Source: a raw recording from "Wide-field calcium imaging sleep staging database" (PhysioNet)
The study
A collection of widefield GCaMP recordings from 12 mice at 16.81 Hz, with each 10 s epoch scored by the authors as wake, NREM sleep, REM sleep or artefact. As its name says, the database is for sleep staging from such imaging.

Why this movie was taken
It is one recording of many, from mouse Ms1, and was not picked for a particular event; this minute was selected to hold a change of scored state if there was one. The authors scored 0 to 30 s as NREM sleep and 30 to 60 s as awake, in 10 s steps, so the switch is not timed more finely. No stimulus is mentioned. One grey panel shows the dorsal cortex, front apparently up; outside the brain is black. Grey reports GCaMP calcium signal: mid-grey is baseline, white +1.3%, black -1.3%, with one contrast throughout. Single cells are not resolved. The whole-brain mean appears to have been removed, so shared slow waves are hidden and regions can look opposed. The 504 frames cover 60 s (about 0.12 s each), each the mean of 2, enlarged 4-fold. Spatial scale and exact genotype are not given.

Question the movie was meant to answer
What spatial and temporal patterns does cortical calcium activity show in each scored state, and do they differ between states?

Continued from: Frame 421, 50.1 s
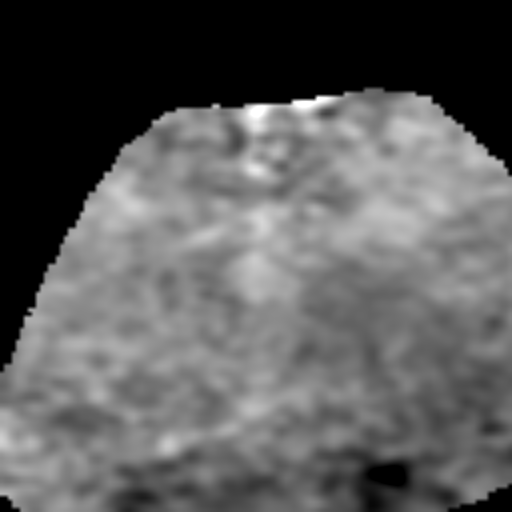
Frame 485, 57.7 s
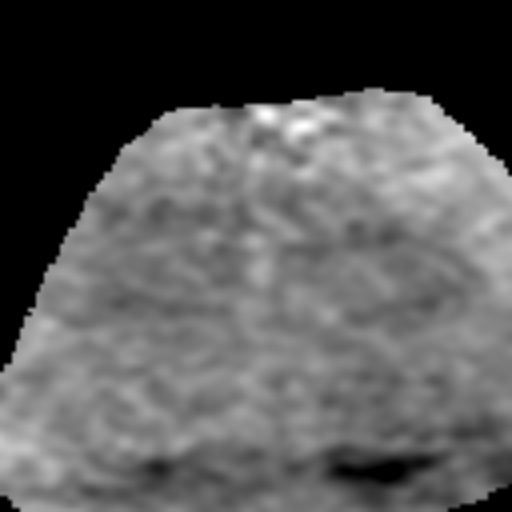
Awake cortex again builds and loses a frontal lead, twice, and without hard-edged shifts. Frontal and frontolateral areas, probably including motor cortex, stay softly high from 50.6 to 55.1 s and peak broadly on both sides near 54 s, with mid-lateral to posterior cortex low. The lead collapses by 55.6 s, and near 56.0 s frontal cortex is slightly below average while posterior cortex of one hemisphere stands about 0.3% high. Frontal calcium is back within half a second, from 56.3 s, and leads until 57.5 s; at 57.7 s a band across frontal cortex is mildly low on both sides, leaving only one frontolateral area high. Neurons at the front are probably recruited and then released, though mean removal could exaggerate the opposition. No movement edge accompanies these swings, so this is the clearest evidence in wake that neurons themselves exchange the lead. It weakens both strength and speed as markers separating wake from NREM.

The anterior midline is dark at 52.6 and 55.2 s but brighter at 53.9 s, during the frontal peak, so it does not simply mirror frontal activity.

The rear spot widens by 51.4 s and stays about 0.8 to 0.9% below average. Blood volume is larger in NREM than in wake in other head-fixed mice (PMC7758068), so sustained filling on waking is not what they would predict; a lasting displacement is at least as likely.

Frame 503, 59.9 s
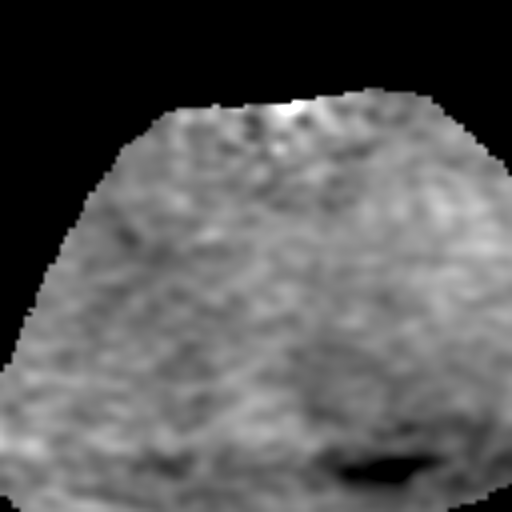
Awake cortex ends the minute with weak, partly one-sided activity and no broad front-to-back split. The bilateral frontal low is gone by 58.4 s, when the map is nearly even. A soft medial patch, probably medial motor cortex, rises by 58.8 s and fades by 59.9 s. From about 59 s, frontolateral cortex of one hemisphere gains relative calcium while its counterpart falls slightly low. The two sides then differ by about 0.4 to 0.5% over broad areas, comparable with the milder front-to-back leads. Neurons on one side are probably recruited more, as one-sided sensory or motor activity would allow, though mean removal could add to it.

The rear dark spot barely changes, and no new hard-edged shift appears. Its persistence still cannot separate vessel filling from lasting displacement.

Over this minute, the strongest and quickest mirrored front-back exchanges came in one NREM stretch, from 10 to 16 s. Elsewhere NREM and wake traded the lead between front and back by similar amounts and with similar mirror symmetry. Abrupt probable movement is the more consistent difference, beginning just before the scored switch. The missing shared signal keeps this single recording from separating the states firmly.

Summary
Cortical areas raise and lower their calcium as neurons are recruited through callosal, corticocortical and thalamic links, and GCaMP pools this over many cells. During scored NREM, frontal and posterior cortex alternated in the lead, often on both sides. Frontal cortex led without a break for about 9 s, peaking near 4.2 s. Posterior cortex then surged near 10.4, 13.6 and 15.1 s, with mid-lateral cortex (probably somatosensory) high at 12.5 s, and led for most of 19 to 26.4 s; frontal cortex led again at 28.6 s. Up and down states probably contribute, but the shared wave was removed.

From 29.4 s, hard-edged opposite changes suggest brain movement, repeating near 33.5, 35.0, 42, 45.4 and 48 s. Between these, awake frontal cortex, probably including motor areas, regained mostly mild leads at 32.0, 39.1, 44.9 and 50.1 s, with broader leads to 55 s and again at 56.3 to 57.5 s. By 59.9 s the map was slightly one-sided. A rear dark spot, probably vascular or displacement-related, was large in later wake.

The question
The movie answers partly. Both states show broad, often mirrored regions trading relative calcium between front and back, in the same arrangement. Within 10 s blocks the front-back difference varied by 0.17, 0.33 and 0.31% (standard deviation) in NREM and 0.27, 0.28 and 0.23% in wake, the latter partly from movement. Only 10 to 20 s of NREM stood out, with about two to three times more variation at 0.5 to 1.5 Hz. Wake could also swing within half a second without movement (40.2 to 40.8 s, 56.0 to 56.5 s). What separates the halves best is abrupt probable movement, which a twitch in sleep could share. Two other minutes from this mouse agree that the pattern is no clean marker: one scored awake throughout had weaker front-back swings, but another reached a stronger posterior lead while scored awake. Slow-wave rate cannot be compared, because the shared signal is missing. Other work found NREM cortex swinging between occipital and anterolateral patterns, and wake favouring the latter (PMC9653484); the mild frontal bias of wake here fits, but one transition cannot establish it.

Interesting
1. Mid-lateral cortex of one hemisphere rose by 0.3 to 0.6% with three of the six probable movements (33.8, 42.3 and 45.9 s), whichever way the rear edges shifted, and the last rise ended while the edge stayed displaced. Somatosensory neurons driven by the movement would do this. Confidence is low to moderate, since tilt can brighten one side. Test with motion-corrected calcium aligned to face and body video, and a calcium-insensitive reference signal.

2. Front and back exchanged the lead differently: mid-lateral cortex was high near 9 s but stayed low at 26.4 to 28.6 s. Both handovers took 1 to 2 s, far slower than slow waves at 26 to 30 mm/s (PMC7189682), so areas may take turns through long-range or thalamic links rather than pass on one wave. Confidence is moderate for the slowness and low for the cause, since mean removal can create opposition. Test with unsubtracted data, propagation analysis and paired electrodes.

3. The rear spot occupies the same place at 0.0, 39.1, 44.9 and 59.9 s, is faint at 28.6 s, and is larger and darker in wake. It was displaced or lost at several shifts and returned over 1 to 3 s as frontal calcium rose. A fixed vessel seen through shifting tissue is the simplest reading; filling is less expected, because blood volume is larger in NREM than in wake (PMC7758068). Confidence is moderate for a fixed structure and low for the cause. Test with motion-corrected haemoglobin reflectance and a vessel map.

